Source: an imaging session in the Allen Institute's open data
# When the mouse stops: gaze, drowsiness and the fading of a change signal in deep visual cortex

When this mouse stopped running, two things happened to its primary visual cortex, on two different clocks. At once, the eye jumped a few degrees sideways, and a partly different set of neurons took over the same familiar pictures. Then, over about twenty seconds, the pupil narrowed and the tissue began to pulse nearly four times a second. In that second state the population still responded to the flashes. But it gave little or no extra response, overall, to a change of picture, the very event the mouse had been trained to report.

A simple comparison of running with rest would merge these effects. Here they can be partly separated, because gaze and arousal did not always move together. Gaze largely decided which cells responded. Arousal went with how strongly they responded, and with whether a change drew in extra cells.

## The circuit and the experiment

Primary visual cortex receives the retinal image through the thalamus, whose axons end most densely in layer 4. The large pyramidal cells of layer 5, just below, send cortical output to the midbrain and other distant targets. Each neuron sees a limited patch of the retina, so its response to a photograph depends on which edges and textures fall in that patch.

This Allen Institute session followed 178 excitatory neurons, 375 micrometres deep, in a seven-month-old male mouse. The cells made the calcium indicator GCaMP6f and were imaged 31 times a second for 75 minutes. The plane probably lies near the border of layers 4 and 5. Of the 53 largest cell bodies, 41 sat in one half of the field, as if that half dipped into layer 5. The surrounding mesh of axons and dendrites, the neuropil, gave a pooled signal of local activity, which was subtracted from each cell's own signal.

The mouse had seen the same eight photographs in 26 earlier sessions and had learned to lick for water when the picture changed. This was its first passive session of this kind, in which the spout is withdrawn and mice normally get their water beforehand. Pictures flashed for a quarter of a second every three quarters of a second for an hour, with 355 changes and 206 omitted flashes. Five minutes of blank grey screen came before and after, and ten showings of a short film closed the session.

The head-fixed mouse ran on a disc through most of the first 22 minutes of pictures, then alternated between running and rest. It was running for 63% of flashes, still but alert for 14%, and drowsy for 17%. "Drowsy" here means still, with the pupil below 85% of its running diameter. It does not mean asleep, and the eye stayed open. Eye angles are approximate, and ranges in brackets are 95% confidence intervals.

## 1. Familiar pictures strongly drive only a quarter of the cells

Activity began to rise 60 to 80 milliseconds after a flash. Only 45 cells gave a clear response, meaning a dependable brightening of at least 2%, and 29 of those did so for just one picture. Together they supplied 67 clear pairings of a cell with a picture. Faint preferences were far more common. With no minimum size, about 140 cells distinguished among the pictures, though such weak signals are hard to separate from the neuropil.

The weakly driven cells were capable of more. The film drove repeatable activity in 120 cells. It brought 88 to a repeatable peak above 5%, whereas freshly changed pictures during running brought only 27 that far. Narrow selectivity is the likely reason, since eight still pictures rarely put the right feature in a cell's patch. Indeed, eight random moments of the film brought only about 38 cells to that level. Long familiarity may also have weakened the responses, but there were no unfamiliar photographs for comparison.

## 2. Stopping changes which cells respond, largely because the eye moves

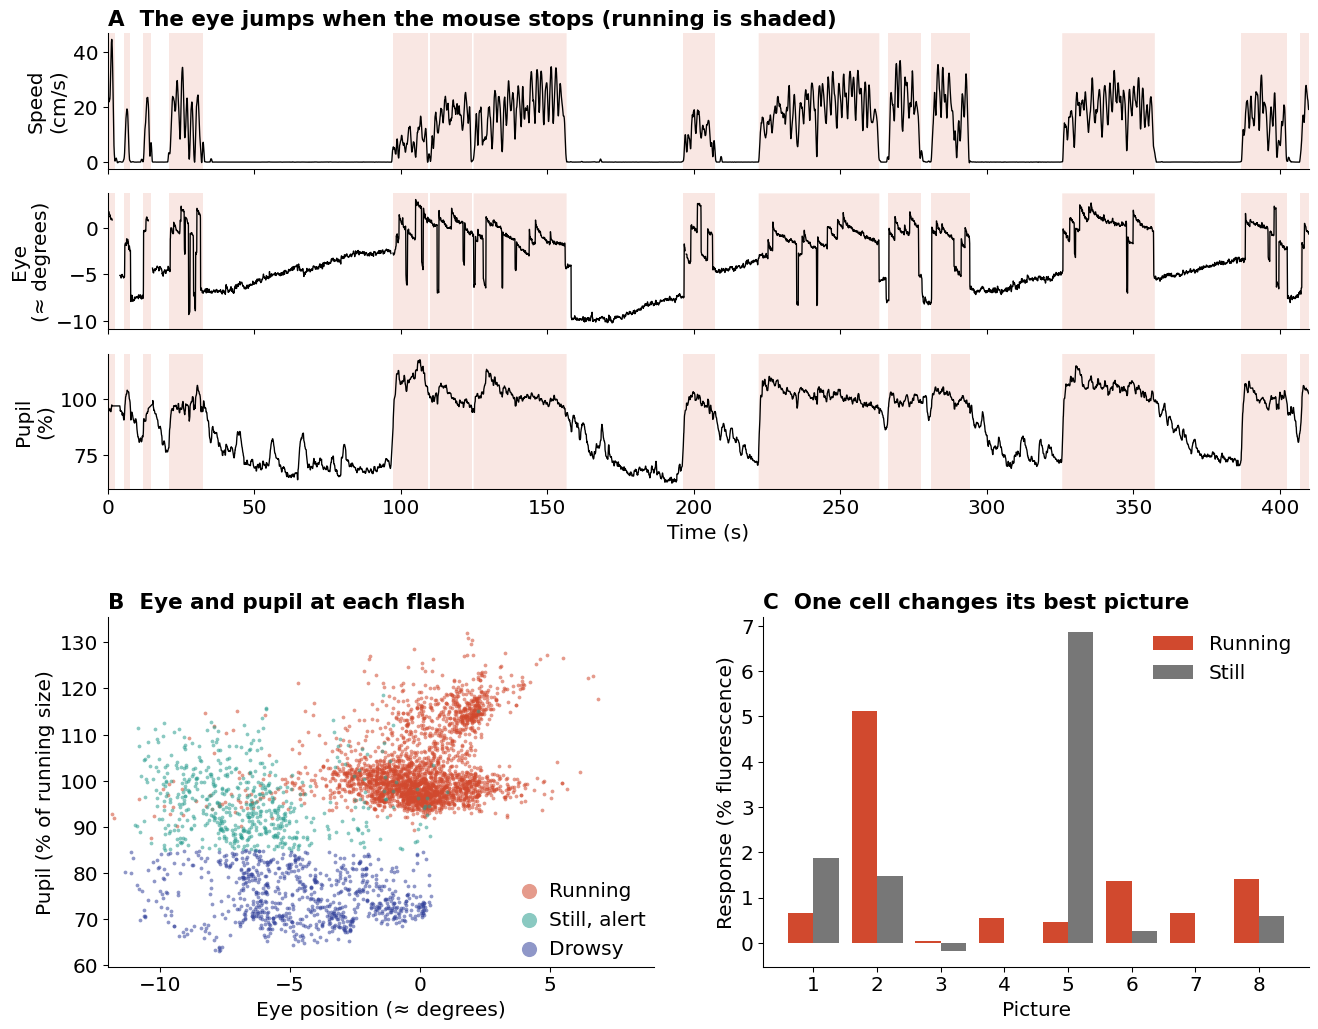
During running the eye stayed near one position, called home here. At 46 of 55 stops it shifted to the same side, and the median shift was about 6 degrees (panels A and B). It then crept back at roughly 4 degrees a minute. Rapid eye movements in head-fixed mice are known to accompany attempted head turns (Zahler and colleagues, 2021), so this mouse may have had a habitual way of twisting as it braked.

The cortex looked quite different on the two sides of a stop. Of 60 clear responses in the last 38 minutes of pictures, 27 were reliably larger during running and eight were larger at rest. Chance produced at most two such differences. A single cell could show both effects, favouring one picture while running and another at rest (panel C). The pattern of responses across cells and pictures correlated at only 0.57 between running and rest. Between early and late running it correlated at 0.92, so slow drift is not the cause.

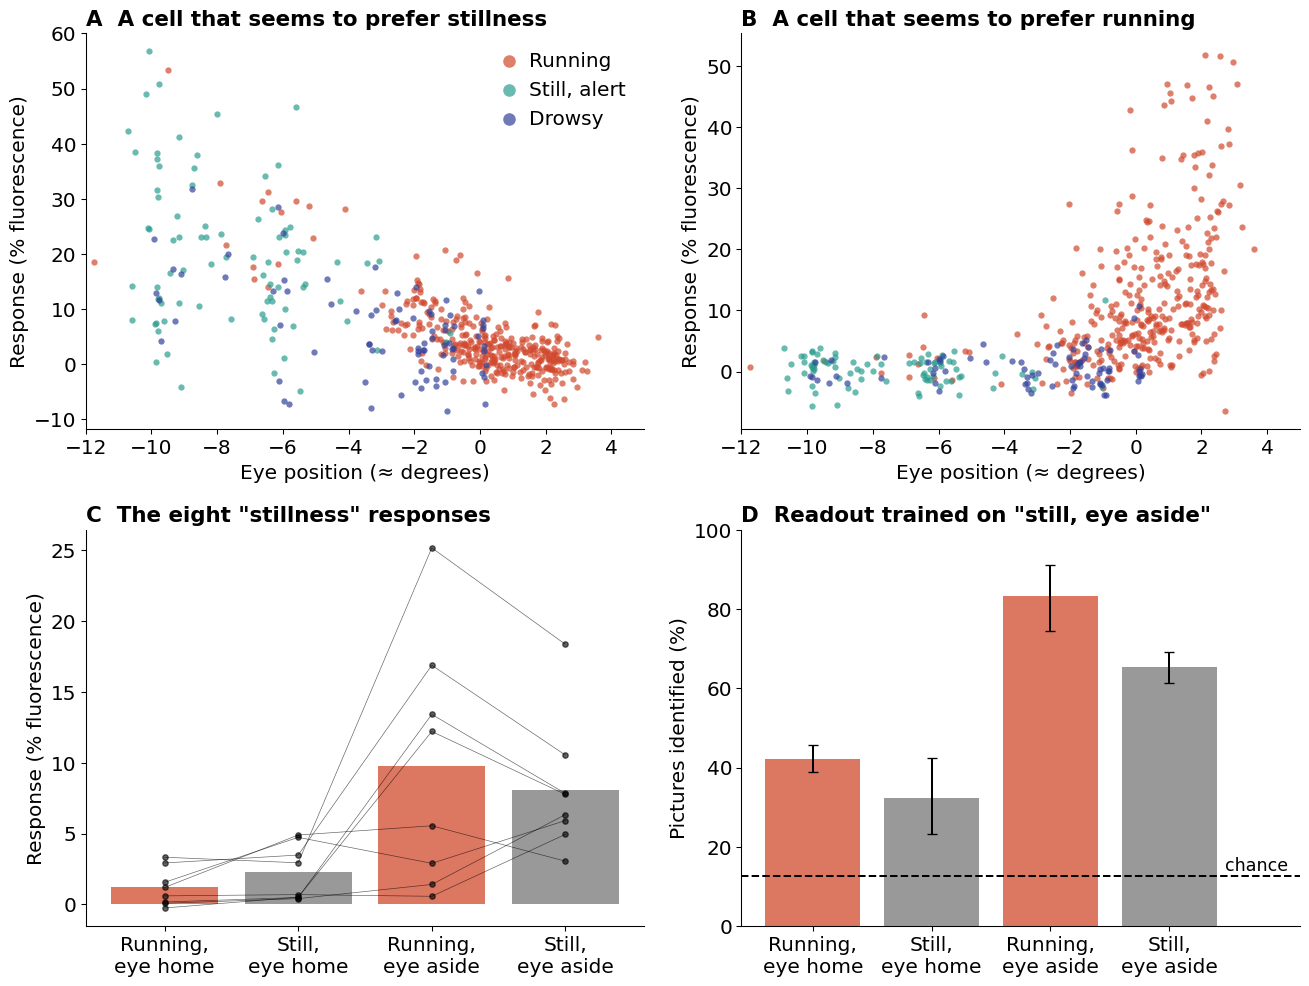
The exceptions show what was happening. On 120 flashes the mouse was running, usually more slowly, with its eye aside. The pattern then resembled rest with the eye aside (0.84) more than ordinary running (0.57). On 256 flashes the mouse was still with its eye near home, mostly late in long rests. The pattern then resembled ordinary running (0.76) more than ordinary rest (0.50).

Single cells followed the eye in the same way (panels A and B, where each dot is one flash). The eight responses that seemed to prefer stillness averaged 1.2% during ordinary running, but 9.8% during running with the eye aside (panel C). Four of them accounted for most of that rise. Within running alone, eye position predicted 10 to 13% of the flash-to-flash variation in clear responses, against at most 4% for speed and pupil size together.

Gaze also affected how the population could be read. A linear readout trained only on the resting mouse with its eye aside named the picture on 83% of running flashes when the eye was also aside. It managed only 42% when the eye was home, with chance at 12.5% (panel D).

The probable mechanism is geometric. A few degrees of rotation slide a contour into one cell's receptive field and out of another's. Receptive fields were not mapped, so a direct signal of eye position remains possible. A shift of focus with posture is a poor explanation, because it could not make one cell brighter for one picture and dimmer for another. Most cells that seemed to be suppressed by running were probably just looking at a different part of the photograph.

## 3. At the same gaze, responses are stronger during running

Gaze was not the whole story. With eye position matched, the clear responses were 2.1 times larger during running than at rest (1.9 to 2.4), and 55 of the 67 went in that direction. Without matching, they were only 1.3 times larger, and the average over all cells was only 14% higher.

Running itself accounts for only part of that doubling. Against alert stillness alone, the factor was 1.6. The running mouse also moved its eye more often, so its cells had less time to adapt to each view. With the time since the last eye movement matched as well, the factor was about 1.7 against all rest and 1.3 against alert stillness (1.2 to 1.6).

Responses fell further as the pupil narrowed. In the motionless mouse, clear responses were 1.5 times larger when it was alert than when it was drowsy. But drowsiness came when the eye had long been steady, and allowing for that left an uncertain 1.2, so arousal and adaptation are hard to separate here. A readout trained on all states named the picture on 88% of running flashes, 71% of still, alert flashes and 53% of drowsy ones. One trained only on ordinary running tolerated a sideways eye fairly well, scoring 78%, yet fell to 48% at rest with the eye home, when the mouse was mostly drowsy.

The cells did not simply fall silent. Large calcium transients, which probably mark bursts of spikes, occurred 1.5 to 1.6 times a minute per cell in all three states. The drowsy cortex was about as active, but its activity said less about the picture.

Stronger visual responses during running are well established, and probably involve both the thalamus and cortical inhibitory cells. Other work found that excitatory cells largely ignore running in darkness (Pakan and colleagues, 2016). Likewise, on the final blank screen these cells produced 0.7 transients a minute during running and 0.8 at rest, though only about a minute of running was available.

## 4. Drowsiness brings a rhythm near 4 hertz

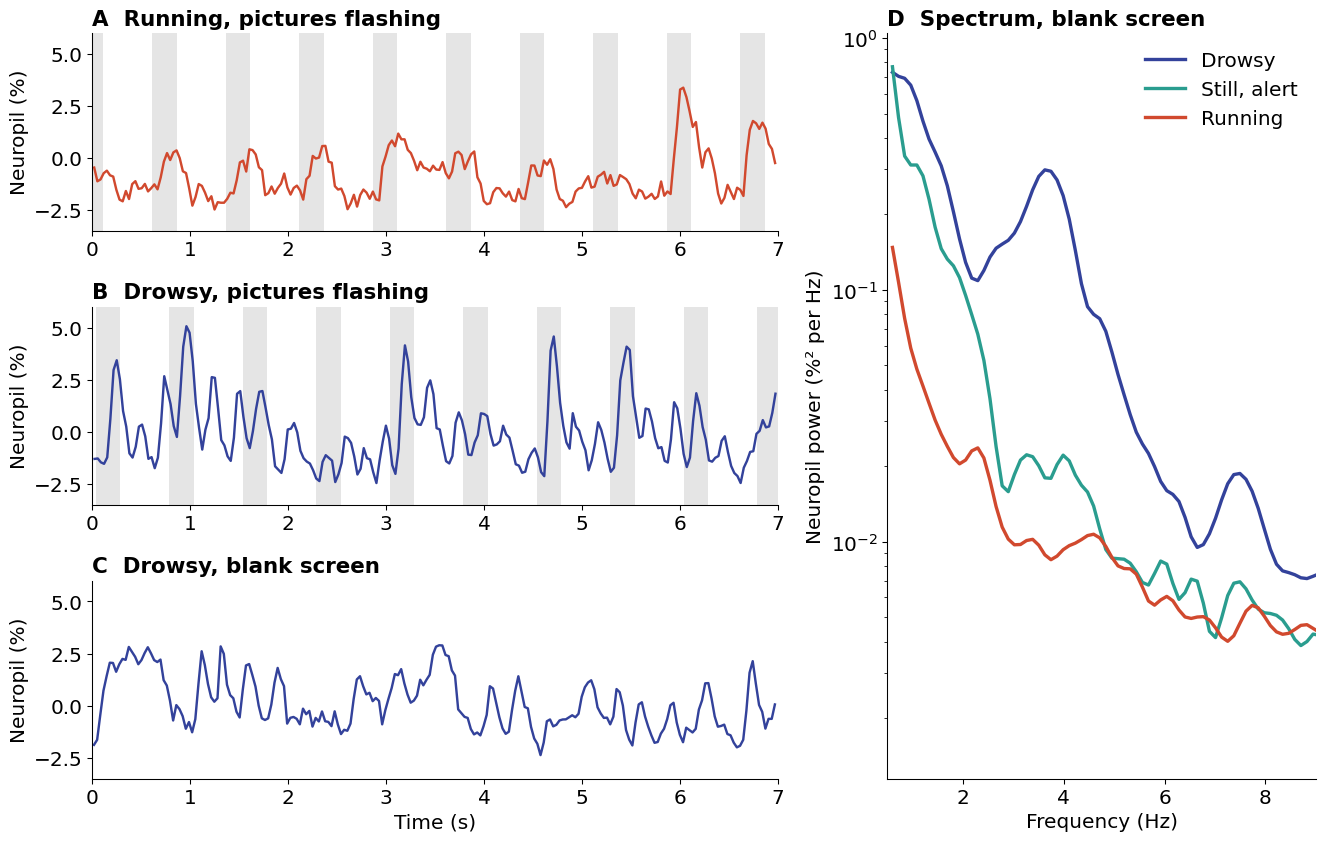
In the running mouse, the neuropil rose once for each flash (panel A, flashes in grey). In the drowsy mouse it also pulsed between flashes (panel B). The pulsing continued on the blank screen (panel C), so it did not need the pictures. There it peaked at 3.6 hertz. Its power between 3 and 5 hertz was seven to ten times that during alert stillness, and 18 times that during running, most of which came an hour earlier (panel D). During the pictures, when running and drowsiness alternated, the two still differed elevenfold.

The larger cycles swung the neuropil by 2.3%, as much as an average picture did. Opposite edges of the field, some 300 micrometres apart, rose and fell together with a correlation of 0.83. The rhythm was unrelated to movement of the brain in the image, which was smaller during drowsiness than during running.

Stopping did not switch the rhythm on at once. Its amplitude had grown by half after ten seconds of rest and about two and a half times after twenty, by which time the pupil had shrunk to 78% of its running size. Across rest periods, amplitude and pupil size correlated at −0.72. The visual response slowed slightly as well. The neuropil reached half its peak at about 95 milliseconds during running and about 125 during drowsiness.

Electrical recordings have found a 3 to 6 hertz rhythm in the visual cortex of immobile, waking mice. It is strongest in layer 4 and has been proposed as a counterpart of the primate alpha rhythm (Senzai and colleagues, 2019). The membrane potential of thalamic relay cells is also known to follow pupil size (Molnár and colleagues, 2021). The likely explanation is that relay cells lose their steady depolarisation as arousal falls, and drive the cortex in rhythmic volleys. The thalamus was not recorded here, so this is an inference.

Mice of this strain occasionally show epilepsy-like discharges (Steinmetz and colleagues, 2017). Those are very large and typically spare visual cortex. This rhythm's modest size and close tie to the pupil favour a normal origin.

## 5. The drowsy population loses most of its extra response to change

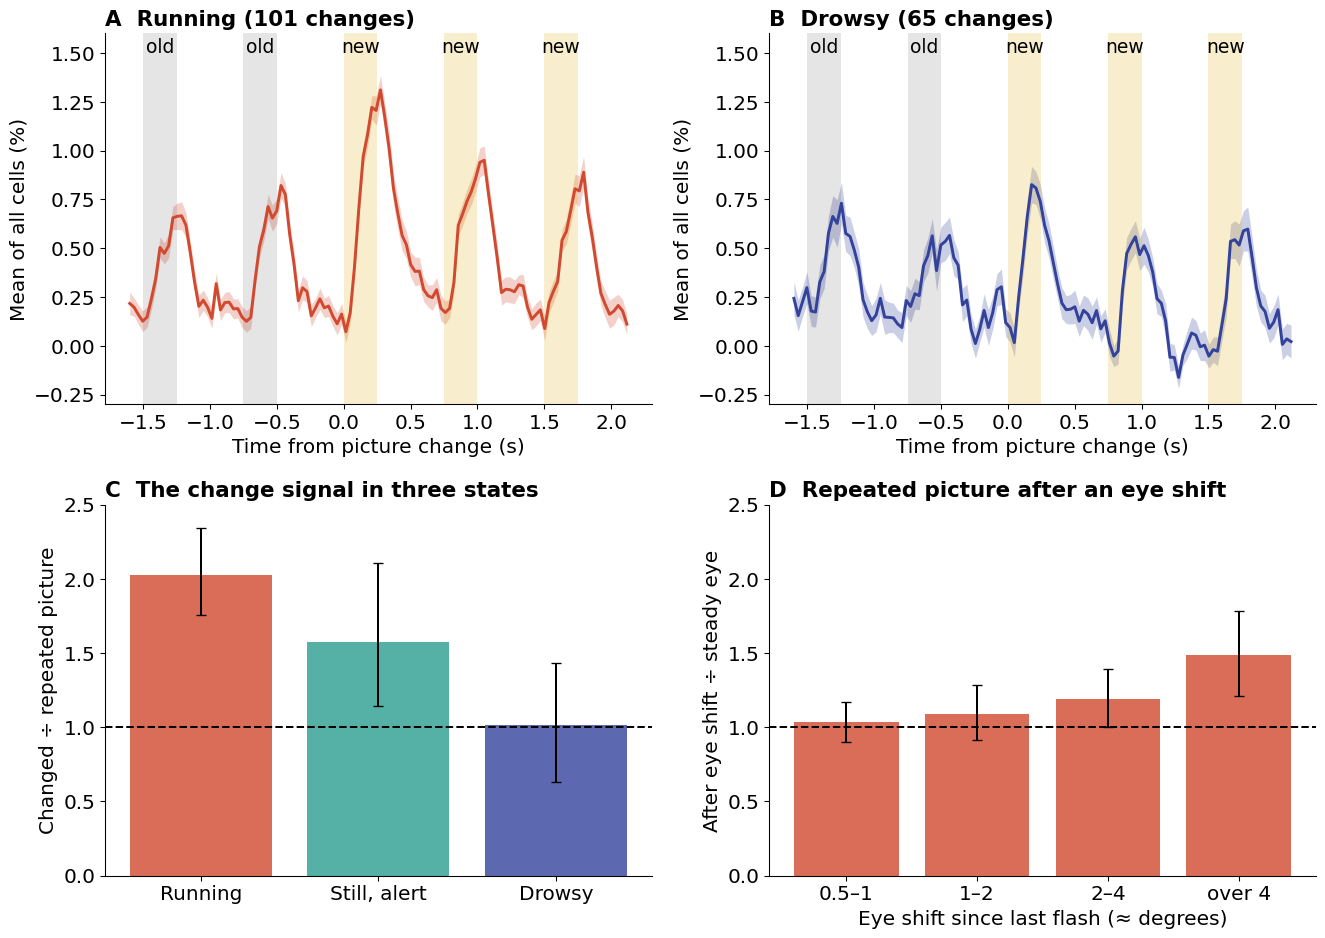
Across the hour, a changed picture evoked 1.6 times the response to a well-repeated one. By its second flash the ratio was already down to 1.1. Such adaptation is the standard result in this task. Modelling suggests that synapses weakened by recent use could hold the short memory needed to detect a change (Hu and colleagues, 2021).

Here the signal depended on state (panels A to C). Over the same final 38 minutes, the ratio was 2.0 during running (1.7 to 2.3), 1.6 during alert stillness (1.1 to 2.1) and 1.0 during drowsiness (0.6 to 1.4). Responses to repeated pictures barely differed, averaging 0.46% across all cells during running and 0.39% during drowsiness. It was the response to change that fell, from 0.93% to 0.40%. The drowsy figure rests on 65 changes from 22 separate rests, and a small boost may survive. The peak in panel B still stands a little above its neighbours, and with less neuropil subtracted the ratio is about 1.3.

Large transients told the same story. In the running mouse, a change set off 3.9 of them across the field, against 2.5 for a repeat. In the drowsy mouse it set off 2.2, against 2.6.

The loss was selective. Cells with a clear response to the incoming picture kept a similar proportional boost, about 1.5 during running and a less certain 1.4 during drowsiness. All the other cells together had a boost of 2.4 during running and 0.9 during drowsiness. The neuropil also kept a reduced boost of 1.4. So evidence of the change still reached this patch of cortex, but it no longer detectably recruited the many weakly driven cells.

One guess is that arousal holds those cells close enough to threshold for a fresh input to tip them over. Another is that the inhibitory phase of the rhythm cuts the response short. In keeping with the second, the drowsy ratio was 1.3 early in the response and 0.8 later, whereas during running it stayed near 2 throughout. Both drowsy estimates are imprecise.

The signal did not require the mouse to act. In the first 22 minutes the animal still braked after a change, losing 9.6 centimetres per second against 1.3 after a repeat, perhaps a remnant of stopping to drink. Later it slowed no more for changes than for repeats. Yet the cortical change signal during running was, if anything, larger then, at 2.0 against 1.6.

## 6. An eye movement makes a repeated picture partly fresh

If adaptation belongs to inputs from particular places on the retina, moving the eye should relieve it even when the screen shows nothing new. The cells behaved that way (panel D above). During running, a repeated picture evoked 1.5 times its usual response when the eye had shifted more than 4 degrees since the previous flash (1.2 to 1.8). A real change gave 1.9 under comparable conditions, and shifts under 2 degrees had little effect. The boost was brief. When the eye stayed aside in the still, alert mouse, the population response fell from 1.0% on the first flash to 0.6% on the next few.

Direction mattered. Shifts away from home gave a ratio of 2.2, while returns gave an uncertain 1.2. Returns after only one or two flashes away gave no boost, whereas longer absences gave about 1.5, as if the inputs serving the home view needed a few seconds to recover. Eye movements on the blank screen also raised activity, by a little under half the added response, so a movement signal or the screen's edge may contribute.

These cells therefore seem to favour a view that has not recently fallen on the retina, whether the screen changed or the eye moved. A downstream circuit that merely summed their activity could mistake the mouse's own glance for a new picture.

## 7. Without pictures, a few cells carry the activity

On the blank screen the average cell produced 0.6 large transients a minute, compared with 1.5 during the pictures and 2.2 during the film. The opening blank period was less than half as active as the later one. A quarter of the cells produced none in nearly ten minutes, while the busiest tenth produced 47% of the total.

This activity had little in common with the picture code. Cells that were busy on the blank screen tended to be busy during the flashes (rank correlation 0.35), but not during the film (0.01). Pairs that preferred the same picture were no more correlated on the blank screen than other pairs, about 0.02 in both cases. Similar responses to the film predicted shared spontaneous activity only faintly. There was no sign that the picture ensembles reassembled on their own, although so few transients could hide a weak effect.

About five cells dimmed by 1 to 3% during particular pictures and rose again in the gaps. They were unusually active on the blank screen, with a median of 2.6 transients a minute against 0.2 for the rest. The count is tentative, because such small dips depend on how much neuropil is subtracted. Nor need a dip mean suppression. The two cells that dipped most were more active overall with those pictures than on the blank screen, so they probably responded to the picture's disappearance.

Omitted flashes produced no population response, and only three cells brightened reliably. Two of them dipped slightly during flashes, and they were also the two most spontaneously active cells in the field. Their rise needs no prediction of the missing picture. More simply, each flash probably recruits inhibition that holds them down, and a longer gap lets them resume firing.

## What this session suggests

This is one plane in one mouse, and arousal was observed rather than controlled. Its sideways glance on stopping may be an individual habit. Within those limits, the same photograph had no single representation in these cells. A few degrees of gaze changed which cells carried it, and their responses weakened as rest went on. The broad recruitment of cells that made a change stand out was strong during running and could not be detected once the animal was drowsy.

